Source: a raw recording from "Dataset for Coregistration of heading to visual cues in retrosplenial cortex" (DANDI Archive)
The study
The authors image calcium activity in mouse retrosplenial cortex, in local neurons or in incoming axons, while a motor turns an air-floated circular chamber with visual cues on its wall around a head-fixed, walking mouse. They ask how this region aligns the sense of heading with visual landmarks.

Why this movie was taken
It is one of many recordings across mice and cue arrangements; nobody chose it for what it shows. This session had identical cues on opposite walls; whether the lights were on is not recorded. Awake female mouse SKKS089 (TITL-GCaMP6s, Slc17a7-Cre) expresses GCaMP6s in excitatory neurons, brighter when a neuron fires. One grey panel shows two-photon fluorescence (920 nm) of cell bodies and neuropil; 1.82 µm pixels, field about 690 µm wide. 180 frames, 0 to 53.7 s, 0.3 s apart. The chamber is still until 3.8 s, then turns from 3.9 s to the end at about 20 degrees/s; starting heading -96 degrees, regained at 22.2 and 40.3 s. The chamber itself is not visible. Each frame averages 3 raw frames, with 2x2 binning, light smoothing and fixed contrast; no motion or bleaching correction. It is an excerpt (raw frames 2457-2996 of 7550), possibly rotated or mirrored.

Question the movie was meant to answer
How, if at all, does activity of individual retrosplenial neurons relate to chamber rotation and to the mouse's heading relative to the two identical cues?

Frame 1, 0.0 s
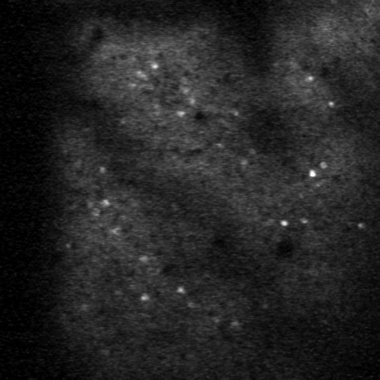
Excitatory neurons of mouse retrosplenial cortex are being filmed at rest, with the chamber still and heading held at -96 degrees. These cells receive visual, motor and thalamic head-direction input, and the region is thought to tie the internal sense of heading to landmarks. Spikes let calcium into the cell body, where GCaMP6s binds it and brightens; its decay over a second or more blurs individual spikes into slow transients.

A few dozen scattered somata stand out, the brightest on the side of the field away from the dark margin, while most labelled neurons probably merge into the diffuse glow of neuropil, the mesh of dendrites and axons. One bright cell has a dimmer ring-like neighbour, as expected when the indicator stays out of the nucleus. Broad dark bands and round dark spots are probably shadows of surface vessels and penetrating vessels. This looks like sparse activity, but a single frame cannot separate recent firing from high resting calcium or strong expression.

Rotation will soon sweep heading through a full circle about every 18 s. A neuron tuned to one heading should brighten once per turn; one driven by either identical cue, if visible, should brighten twice, about 9 s apart.

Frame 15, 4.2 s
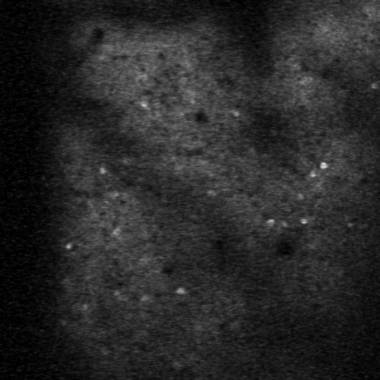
Individual neurons fire at different times even though heading is almost constant: the chamber turned only in the last 0.3 s, through about 6 degrees. The brightest cell at the start fades over about 2 to 3 s, while its ring-like neighbour flares by 1.8 s, peaks near 2.4 s and then declines. In the row near the penetrating vessel, one cell likewise dims as the one beside it rises by 1.5 s and stays bright until about 2.7 s. Such opposite changes in adjacent cells, with the tissue texture and vessel shadows unchanged, argue against a focus shift and show that much of the initial brightness was recent firing, not strong expression.

Several cells in the upper cluster also fade, probably as calcium from earlier spikes is cleared. These changes cannot reflect changing heading; locomotion, arousal or ongoing network activity may drive them. They set a baseline of untuned variability. One cell beside the upper cluster brightens from 3.6 s, just before the chamber moves, so rotation did not start its firing.

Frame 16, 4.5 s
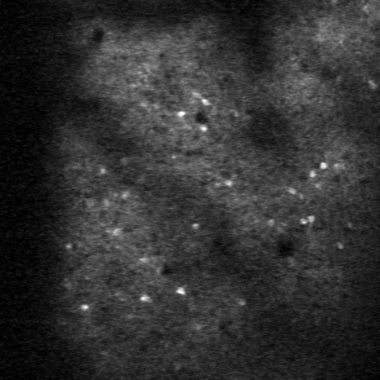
The cortex answers the start of rotation as a population. Within 0.3 s neuropil brightens across the whole labelled field, to about a third above its level while the chamber was still, and about twice as many cells gain brightness as lose it. Three cells around the upper penetrating vessel light up, and others appear mid-field and near the lower one. GCaMP6s can rise this fast. The tissue does not move sideways, and the unlabelled margin brightens far too little to account for the rise, so shared spiking is the likeliest cause. A small depth shift may still influence which cells appear.

In two other mice filmed with identical cues, neuropil also rose as rotation began. Retrosplenial cells follow passive head rotation mainly through vestibular input (PMC8823706), but here the head is fixed and only the chamber turns, so visual motion, startle or a change of gait are better candidates. The chamber has turned only about 12 degrees, too little to establish heading tuning.

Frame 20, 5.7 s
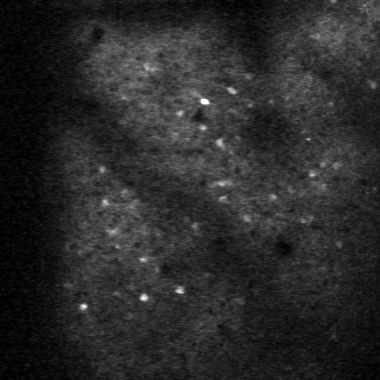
The shared response to rotation onset decays while individual neurons follow separate schedules. Neuropil falls from a third to about a tenth above its still level within about 1.2 s, as expected when spiking slows and GCaMP6s releases calcium. The cell bordering the upper penetrating vessel on its far side from the dark margin nevertheless jumps in brightness by 4.8 s and stays intense through 5.7 s, so it probably fired a burst and kept firing. A neuron farther from that vessel rises from 4.8 to 5.1 s and holds. Meanwhile two of the vessel's other bright neighbours, one cell of a bright pair across the field, and the pair near the lower vessel dim over about a second.

Some depth drift probably accompanies this: the upper vessel's outline changes shape, and an elongated cell appears between 5.4 and 5.7 s, which could be spiking or entry into the plane. Heading has swept about 34 degrees since onset, so heading, motion onset and behaviour cannot yet be separated; the sustained cell becomes informative if it brightens again one turn later, or half a turn.

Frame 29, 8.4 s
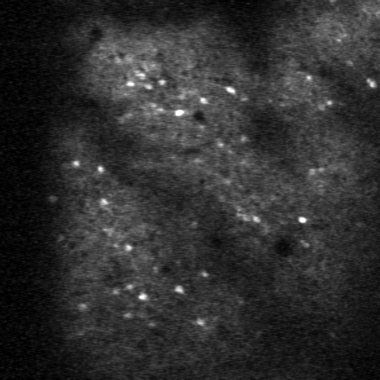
The imaging plane probably moves in depth twice, so much of the turnover between 6.6 and 8.1 s is a change in which neurons are sampled. From 5.7 to 6.6 s most cells hold or fade slowly, apart from a pair that lights up in the upper cluster. The tissue then slides about 3 µm at 6.9 s. By 7.2 s a different set appears in the cluster, and two neurons across the broad vessel shadow almost vanish, then return by 8.4 s in the same places. Even the unlabelled texture differs during this excursion, which favours tissue movement, perhaps from the mouse's stepping or posture.

By 8.4 s neuropil also brightens by about a sixth, and far more cells gain than lose, so a shared rise in firing probably begins as the plane returns. Some separate firing is credible too: the elongated neuron near the upper vessel brightens steadily from 7.2 to 8.1 s, as expected if spikes keep adding calcium. The sustained cell bordering that vessel dips at 7.2 s and recovers by 7.8 s, so that dip probably reflects movement.

Heading has now swept about 90 degrees since onset. Tuning claims need the same cells to brighten again at matching headings, in the same plane.

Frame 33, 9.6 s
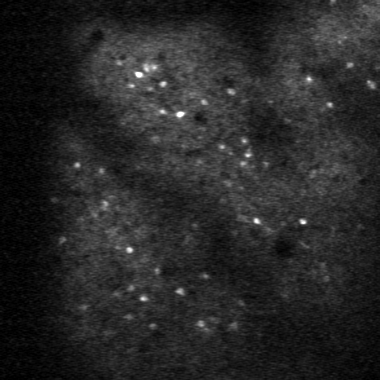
A shared rise in cortical activity crests at 8.7 s and then decays. Neuropil reaches about a quarter above its earlier level and loses half of that within 0.6 s. Cells in the upper cluster, one next to the bright neuron bordering the upper vessel, and several mid-field and near the lower vessel all gain brightness with it, then many fade over the next second. The fading cells stay in place, at the pace expected of GCaMP6s after a burst, so shared spiking fits better than cells entering the plane. The tissue also slides by 2 to 3 µm at the crest, perhaps because the mouse moved.

Against that background some neurons keep their own time. The elongated neuron and the one between it and the vessel fade gradually through 9.6 s. One small mid-field neuron climbs from 8.7 to 9.3 s while its neighbours change little, probably from its own spikes. The bright vessel-bordering cell holds throughout.

Heading has advanced about 110 degrees since onset, with none yet repeated, so these peaks remain candidates, not tuning.

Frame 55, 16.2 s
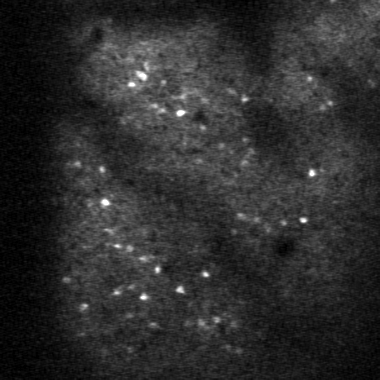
The active set shifts across the cortex: neurons around the upper vessel and mid-field quiet down while several beyond the broad vessel shadow become more active. From 9.6 to 12.9 s the upper cluster fades over successive seconds, fitting GCaMP6s decay after reduced spiking. Two lower neurons stay bright nearly throughout, so the loss is not uniform. One cell across the shadow brightens by 12.9 s and remains bright, and another jumps at 13.5 s and holds, probably from sustained firing.

That jump coincides with a shared rise: neuropil climbs by about a fifth from 12.9 to 13.5 s with little sideways movement, then subsides. By 16.2 s upper-cluster cells, an isolated neuron above the lower vessel and the surrounding neuropil brighten together again, by about a quarter. Shared arousal- or locomotion-related drive could explain both; the tissue shifts by 2 to 3 µm in the second.

The cell bordering the upper vessel nearest the dark margin dims to under half by 12.9 s and rebounds at 13.5 s. Its jumps at 4.5, 8.4 and 13.5 s, about 9, 87 and 187 degrees past the start, track the shared rises rather than one heading. Heading is about 240 degrees past onset and has not yet repeated.

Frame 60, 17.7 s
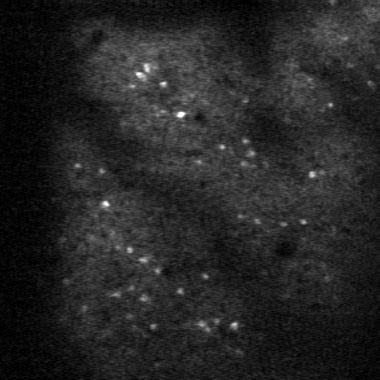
A shared rise in cortical activity peaks and subsides, leaving a few neurons active on their own schedules. The neuropil, already bright at 16.2 s, peaks at 16.5 s at nearly a third above its earlier level and loses half of that by 17.4 s, along with many somata near the lower vessel and beyond the broad shadow. Neuropil averages many processes and is less sensitive to small depth shifts than single cells, so this decline favours a real population component, perhaps tied to arousal or walking, over a plane shift alone.

Against that fall, one neuron beside the upper cluster rises by 16.8 s and holds, and another near the bottom of the labelled region climbs until about 17.1 s and stays bright, probably through their own spiking. Several mid-field cells appear together at 16.5 s, at the crest; shared spikes fit, although a shift of 2 to 3 µm at that time means that some may have entered the plane.

The upper vessel-bordering cell remains bright. Heading is about 270 degrees past onset, still unrepeated, so none of this demonstrates tuning.

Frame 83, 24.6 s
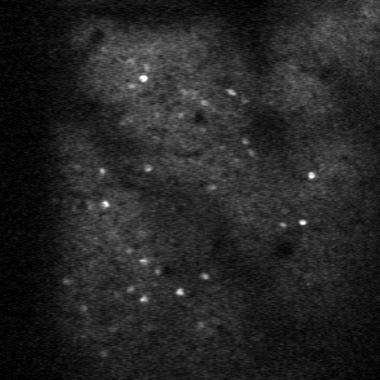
Heading has now passed its starting angle, allowing a first one-turn comparison, and it finds no clear repeat around the upper vessel. The neighbour that was intense around 6 s, on the vessel's far side from the dark margin, is only modestly bright at the same heading near 24.6 s. The neighbour nearest the dark margin stays bright through about 21.6 s and fades to under a third by 24.6 s; it was also fading at this heading in the first turn. Its loss fits falling spiking and GCaMP6s calcium release. The plane differed around 6 s, so this comparison is weak evidence against tuning, not proof.

Neuropil and many somata brighten together at 20.1 s, by about 15%, and dim by 21.0 s with little tissue movement, probably another brief shared drive. Most of the upper cluster then fades, while one member intensifies from 22.2 to 24.6 s, probably from its own firing. A pair in this cluster lit up near this heading last turn, one of them in about the same place, a candidate repeat.

The bright neuron beyond the broad shadow persists through about 135 degrees of rotation, suggesting broad or untuned activity, or strong expression.

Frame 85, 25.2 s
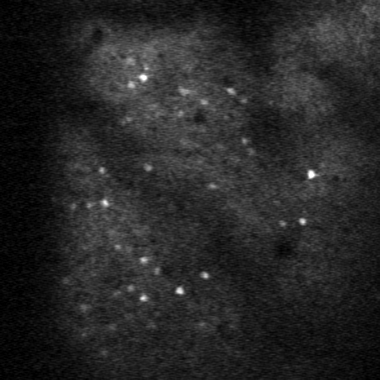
The recorded population is largely stable here, with most neurons holding their calcium, until a small tissue movement by 25.2 s probably changes how some are sectioned. Many somata move together by a few micrometres, and a neuron bordering the vessel shadow changes from a ring to a more filled spot, as expected when the plane moves from its nucleus toward cytoplasm. Two faint cells on the side near the dark margin emerge as others there fade, so these gains and losses are weak evidence of spiking.

The brightest upper-cluster neuron stays intense, consistent with continued firing or slow calcium clearance. Its neighbour brightens mostly in the last 0.3 s, as does the bright neuron across the broad shadow; new spikes or the shift could explain either. The upper cluster also brightened at 16.2 s, half a turn earlier, but alongside the neuropil, so this is not yet evidence of twofold cue tuning.

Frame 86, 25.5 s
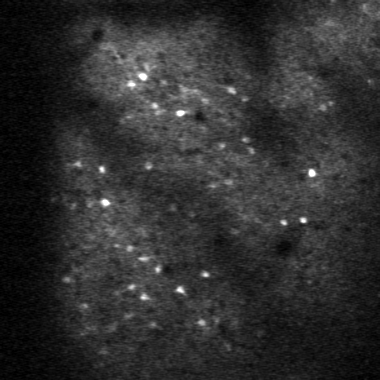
A population-wide rise in firing begins. Within 0.3 s neuropil brightens by about a quarter, and roughly four times as many cells gain brightness as lose it; losses are no commoner than in quiet stretches. The neuron bordering the upper vessel goes from faint to intense, while scattered cells below the upper cluster, mid-field, near the dark margin and across the broad shadow emerge together, many in places where cells also brightened at 8.7 and 16.5 s. Recurring gains without matching losses fit a shared burst better than an exchange of imaging planes. The tissue does shift by about 2 µm, and thin dendrite-like processes appear beside the brightest cluster neuron, so movement, perhaps of the walking mouse, probably accompanies the burst and adds some cells.

Heading is about 66 degrees past the start. The shared rise at 16.5 s came half a turn earlier, as a response to either identical cue would, but those at 13.5 and 20.1 s do not fit that spacing. The vessel-bordering neuron returns with the population, as it did at other headings, so it follows these shared rises more closely than heading.

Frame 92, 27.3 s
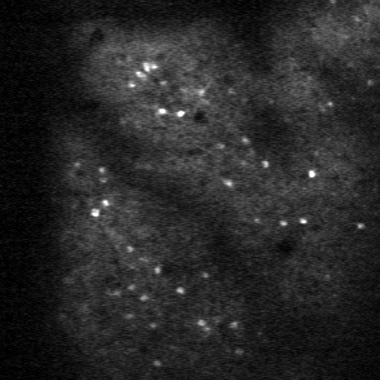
The population-wide rise crests and passes while some neurons fire on their own schedules. Neuropil peaks at 26.1 s, more than two fifths above its level before the rise, and is nearly back by 27.3 s. Two upper-cluster cells and several mid-field neurons jump at 25.8 s. One mid-field neuron then fades over about a second, as expected when GCaMP6s releases calcium, while another stays bright until 27.0 s. The tissue, displaced by about 3 µm at the crest, is back in place by 27.0 s with many of these cells still bright, so most of the gain was firing and not a visit to another plane.

Against the fall in neuropil, the cell beside the neuron bordering the upper vessel jumps at 25.8 s and again at 27.0 s, and one toward the dark margin becomes intense at 27.0 s, probably from their own spikes. A neuron with a visible dendrite emerges above the vessel at 27.0 s, perhaps partly by entering the plane.

The crest came about 80 degrees past the starting heading, close to where a shared rise peaked at 8.7 s. This is a candidate one-turn repeat, though shared rises have also come at other headings.

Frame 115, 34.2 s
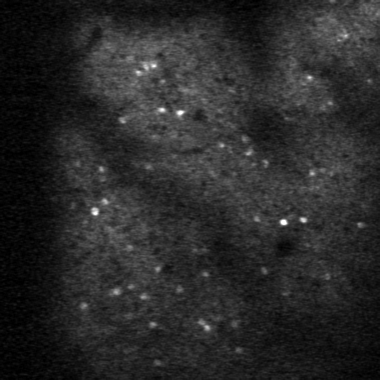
The cortex quiets, then a shared rise at 31.8 to 32.1 s lifts neuropil by about a fifth and brings many cells up. Somata dim through 29.7 s, as expected when spiking slows, although the cell beside the neuron bordering the upper vessel stays bright for several seconds. At 31.8 s the vessel-bordering neuron jumps from faint to intense within about half a second. Compact cluster cells follow by 32.7 s, and a ring-like cell toward the dark margin climbs gradually until about 34 s. These separate time courses favour spiking over one refocusing step, though the tissue jolts by about 2 to 3 µm at 31.8 s.

One neuron just above the lower vessel rises from near background at 31.5 s to intense by 33.0 s while its neighbour stays bright, so new spiking is likely. A cell in the diagonal shadow climbs from 31.2 s, peaks near 31.8 s and fades over about 2 s, also plausible as a calcium transient.

The vessel-bordering cell returns about 190 degrees past the starting heading, close to its return at 13.5 s last turn. That is a candidate one-turn repeat, but both returns came with shared rises and it has returned at other headings too.

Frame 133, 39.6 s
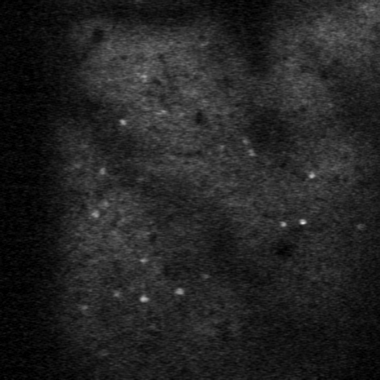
Activity ebbs across the labelled cortex, with most cells, including the upper cluster and those across the broad shadow, dim by 36.9 to 37.8 s. Unlabelled texture stays much the same from 36 to 39.6 s and the tissue drifts by less than about 2 µm, so falling spiking and calcium clearance explain this better than loss of focus. Many cells had already dimmed by 35.1 s and partly recovered at 35.7 to 36.0 s, when neuropil rose by about a tenth, probably a small shared burst.

Some firing stands out. The neuron above the lower vessel that rose at 31.8 s falls back over about 2 to 4 s while its neighbour brightens again and holds, completing a rise and decay expected from a burst followed by calcium clearance. The ring-like cell toward the dark margin stays intense, filled by 36.0 s, until 37.8 s, then fades over about 2 s, probably a sustained discharge that then stops.

The cell bordering the upper vessel is nearly lost by 38.7 s, though it was bright near this heading one turn earlier. In a plane that has changed little, that counts against simple heading tuning.

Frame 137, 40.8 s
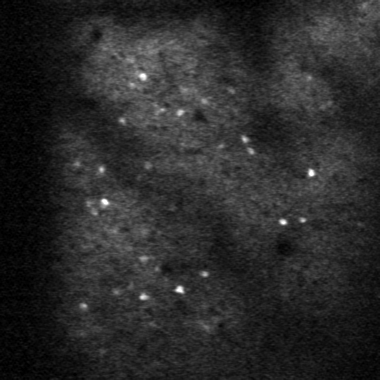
A shared rise in firing begins between 40.5 and 40.8 s, after one neuron has become active on its own. In that step neuropil brightens by about a seventh, and three times as many cells gain brightness as lose it: a cell bordering the upper vessel, one toward the dark margin and one of the pair above the lower vessel all become bright, and faint somata emerge around them. The tissue shifts by about 2 µm at the same moment, so some cells may have entered the plane, but losses stay few, which favours shared spiking in a mouse that moved.

Before that step, an upper-cluster neuron rises from near background at 39.6 s to twice as bright by 39.9 s, looks ring-like by 40.2 s, then fills and intensifies, probably from its own spikes. The other neuron above the lower vessel fades gradually, consistent with calcium clearance.

Heading regains its start at 40.3 s. An upper-cluster neuron in the same place also intensified just after this heading one turn earlier, a candidate repeat, though that cell was bright at many other headings as well.

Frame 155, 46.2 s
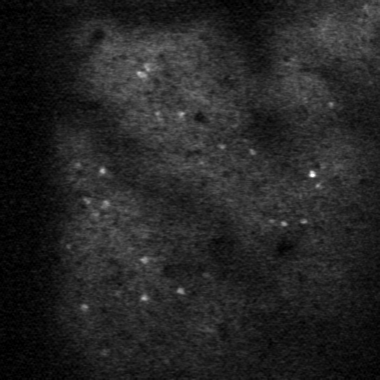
The shared rise in activity crests at 41.4 to 41.7 s and then subsides. Neuropil peaks about a quarter above its earlier level, along with the upper cluster, the cell bordering the upper vessel and scattered neurons near the bottom of the labelled region. The tissue is displaced by 3 to 4 µm at the crest, so a depth shift may help some cells appear.

Neuropil is already lower by 42.6 s, yet one upper-cluster neuron strengthens until about 43.8 s beside its fading neighbour, probably through its own spikes. Between 43.5 and 44.4 s the cluster, the vessel-bordering cell and one of the pair above the lower vessel dim together. They remain visible in place, so falling calcium is the likelier reading. The bright neuron across the broad shadow stays bright.

The vessel-bordering cell is intense about 28 to 64 degrees past the starting heading. In the first turn it faded over those headings, in the second it was faint at 48 degrees, and it has been bright at many others. It follows the shared rises more closely than heading.

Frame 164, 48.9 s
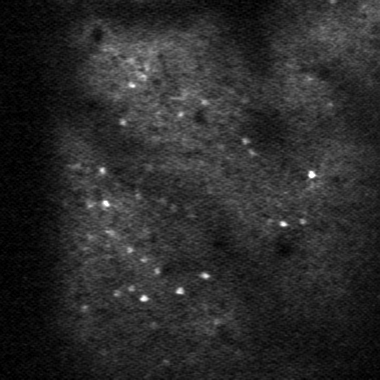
Activity builds over about a second, first in a few neurons and then across the population. Through 47.4 s the upper cluster and the cell bordering the upper vessel dim, as expected with calcium clearance. From 48.0 s neuropil climbs steadily, reaching about 15% above its earlier level at 48.9 s. One neuron near the bottom of the labelled region climbs from faint to bright between 48.0 and 48.6 s, and a cell beyond the upper vessel emerges gradually; their own spiking is plausible.

At 48.9 s a cluster cell, the vessel-bordering neuron and a scattered row of lower somata brighten within 0.3 s. The tissue moves by only about 1 µm, so shared firing is the main cause; a thin process beside the upper vessel may owe something to a small depth change.

The neuron above the lower vessel intensifies about 172 degrees past the starting heading, as it also did at 40.8 and 31.8 s, each about half a turn apart. That is a candidate twofold response to the identical cues, but every jump came with a shared rise and none came at these headings in the first turn. The vessel-bordering cell returns near the headings of its returns at 13.5 and 31.8 s, yet it has returned at other headings too.

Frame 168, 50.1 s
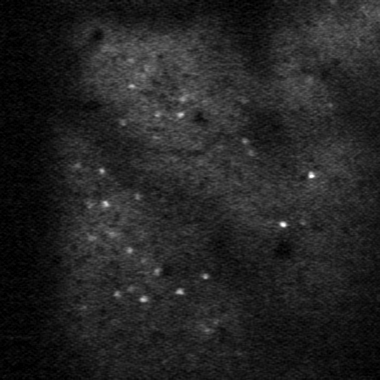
The shared rise in activity subsides: neuropil, high at 48.9 s, falls steadily by 50.1 s, and many upper-cluster and lower somata dim over the same second, as expected when spiking slows and GCaMP6s releases calcium. Because neuropil and cells fade together with little tissue movement, reduced firing fits better than defocus.

Against that decline, the bright neuron beside the upper vessel strengthens at 49.2 s, holds to 49.8 s and then eases, while a fainter neighbour appears by 49.5 s; both are probably spiking. A second cell bordering the vessel fades instead. The branching process nearby sharpens and then shrinks to a spot, so a small depth shift may contribute.

Heading is about 196 degrees past its start. Shared rises crested at similar headings in the two earlier turns, at 13.5 and 32.1 s, a candidate once-per-turn repeat. But those at 8.7, 16.5, 20.1, 26.1 and 41.4 s came elsewhere, which favours arousal or walking over one heading. Some of these lie roughly half a turn from each other, so a weak twofold influence of the identical cues cannot be excluded.

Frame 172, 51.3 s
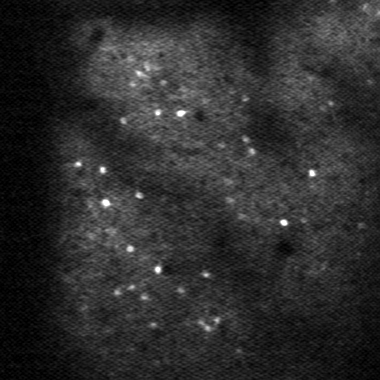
Population activity rises again, after one neuron has fired on its own. That neuron, beside a small dark spot among the lower cells, jumps from faint to intense by 50.4 s while most others hold or fade, so new spiking is likely. The neuron above the lower vessel loses nearly half its brightness between 50.4 and 50.7 s... and regains it by 51.3 s; a fall over 0.6 s from 50.1 s is within reach of GCaMP6s in transgenic cortex, with half-decay of about 0.4 to 0.7 s (PMC4177405), so a pause in spiking may suffice.

From 51.0 to 51.3 s neuropil brightens by about a quarter over its 50.7 s level, and cells toward the dark margin, the cell bordering the upper vessel and its neighbour brighten with it; an elongated upper-cluster cell emerges. Gains far outnumber losses, which favours a shared burst. The tissue also shifts by 2 to 3 µm, so movement of the mouse probably accompanies it.

Heading is about 220 degrees past its start. The vessel-bordering cell returned about 30 degrees earlier in each previous turn, and it already brightened at 48.9 s in this one, so this return does not strengthen a case for tuning.

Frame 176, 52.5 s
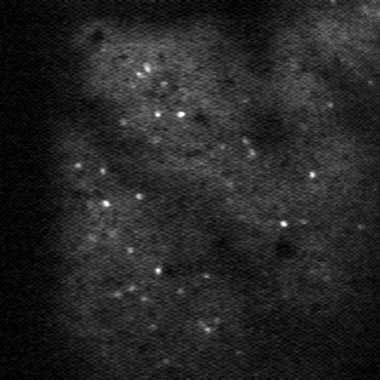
The shared rise in activity subsides again, with little turnover of cells. Neuropil dims gradually from 51.6 to 52.5 s, and the cells toward the dark margin and most lower somata fade in place over about a second. That graded loss, in a largely constant set of neurons and a steady plane, fits reduced spiking and GCaMP6s calcium clearance.

Against the decline, the elongated upper-cluster neuron jumps by 51.6 s, stays bright to 52.2 s and then eases, with two neighbours briefly stronger. The tissue is still settling at the first step, but the persistence supports some spiking. The neuron bordering the upper vessel dims only slightly.

Heading is about 243 degrees past its start. The same cluster position also brightened near this heading at 16.5 to 17.1 s, two turns earlier, but it was bright at many other headings too. The shared rise crested about 25 degrees earlier in the turn than the one at 16.5 s, too close to count against heading and too rarely repeated to support it.

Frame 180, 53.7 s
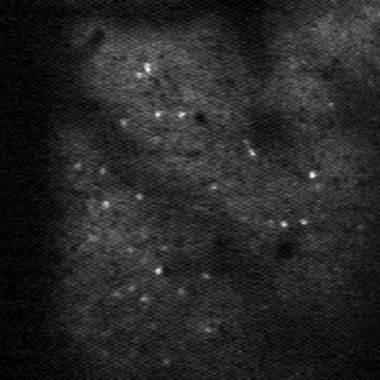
Firing in several neurons probably keeps winding down, while a few cells become active at the end. The cell bordering the upper vessel fades in place over about a second while its neighbour dims less, fitting its own calcium clearance. The brightest cell toward the dark margin weakens steadily through 53.7 s. Neuropil changes little, so no strong shared rise is evident.

At 53.7 s one of the pair above the lower vessel jumps while its partner stays dimmer than before, an upper-cluster neuron strengthens and a mid-field cell, faint at 53.4 s, emerges. New spikes are the likeliest cause, since the tissue does not move sideways and other cells keep their places. A soma bordering the vessel shadow brightens as a narrow streak, which leaves room for a slight depth change.

Heading ends about 267 degrees past its start, where the vessel-bordering cell stayed bright at 17.7 s but now fades. Across 2.75 turns, no neuron shows reliable once-per-turn firing. Some cells recur at intervals near half a turn, but mainly as part of shared rises, so twofold cue tuning is neither shown nor excluded.

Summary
Excitatory retrosplenial neurons combine visual, motor and head-direction input. Their spikes admit calcium, which brightens GCaMP6s for about a second. Here a sparse, scattered population was active even before rotation, with neighbouring cells brightening and fading at different times. As the chamber began turning, at 4.5 s, neuropil jumped to about a third above its still level within 0.3 s, many cells lit up, and the response decayed over about a second. Between 6.6 and 8.4 s the imaging plane moved and returned, changing which neurons were sampled. After that it stayed fairly steady, and activity came mainly as shared rises of neuropil and many somata, cresting at 8.7, 13.5, 16.5, 20.1, 26.1, 32.1, 41.4, 48.9 and 51.3 s, each 14 to 44% above its preceding level and half decayed in 0.6 to 0.9 s. Gains far outnumbered losses at the steepest steps, so these were mostly firing. Tissue shifts of up to about 3.5 µm often came with them. Between rises, single cells fired on their own, such as the neuron above the lower vessel that rose from 31.5 to 33.0 s and decayed over 2 to 4 s.

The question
Rotation onset probably drove the population: two other mice filmed with identical cues showed similar rises of about 27 and 44%. A second clip of this mouse rose less, and two swapped-cue clips little. Visual motion, startle or walking could be the cause.

Heading tuning is not established. Fitting each cell to heading once per turn did no better than chance (4% of 164 active cells passed at p < 0.05). Headings at 9.6 and 46.2 s are nearly equal, yet the bright cells differ. The cell bordering the upper vessel returned at 13.5, 31.8 and 48.9 s, within 20 degrees of one heading, but also at 8.4, 25.5 and 40.8 s, each time with a shared rise. Twofold cue tuning is also unproven. Cells recurred most strongly every 8 to 9 s, which 45 s cannot separate from a half turn of 9 s, and the neuron above the lower vessel jumped at 31.8, 40.8 and 48.9 s. But the shared rises do not cluster significantly at half-turn headings, and they carry part of this rhythm. Movement and only 2.75 turns could hide weak tuning.

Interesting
1. Six shared rises (8.7, 16.5, 26.1, 32.1, 41.4 and 51.3 s) recruited overlapping cells; those at 4.5, 13.5, 20.1 and 48.9 s recruited mostly others. The six also came with the larger tissue shifts. A recurring ensemble active when the mouse moves would explain this (moderate confidence), as would a repeated small depth shift revealing the same cells (less likely alone). Brief epileptiform events, seen in a few mice of related indicator lines at 0.1 to 0.5 per second (PMC5604087), are a further possibility (low confidence). Test with body video, pupil size, a calcium-independent red label and field-potential recording.

2. The rotation-onset response suggests a population signal for the start of motion, without vestibular input because the head is fixed (moderate confidence that it is neural; low for the cause). Test by rotating in darkness, or with a blank wall, over many onsets while measuring walking speed.

3. The brightest cell at 0.0 s faded by 3.6 s, stayed dim from about 7 to 15 s, jumped at 15.9 s and was bright for most of 18 to 32 s, through most of a turn. From 10 s on the plane changed little, so this is probably persistent, untuned firing and not strong expression (moderate confidence). Test with targeted electrical recording.

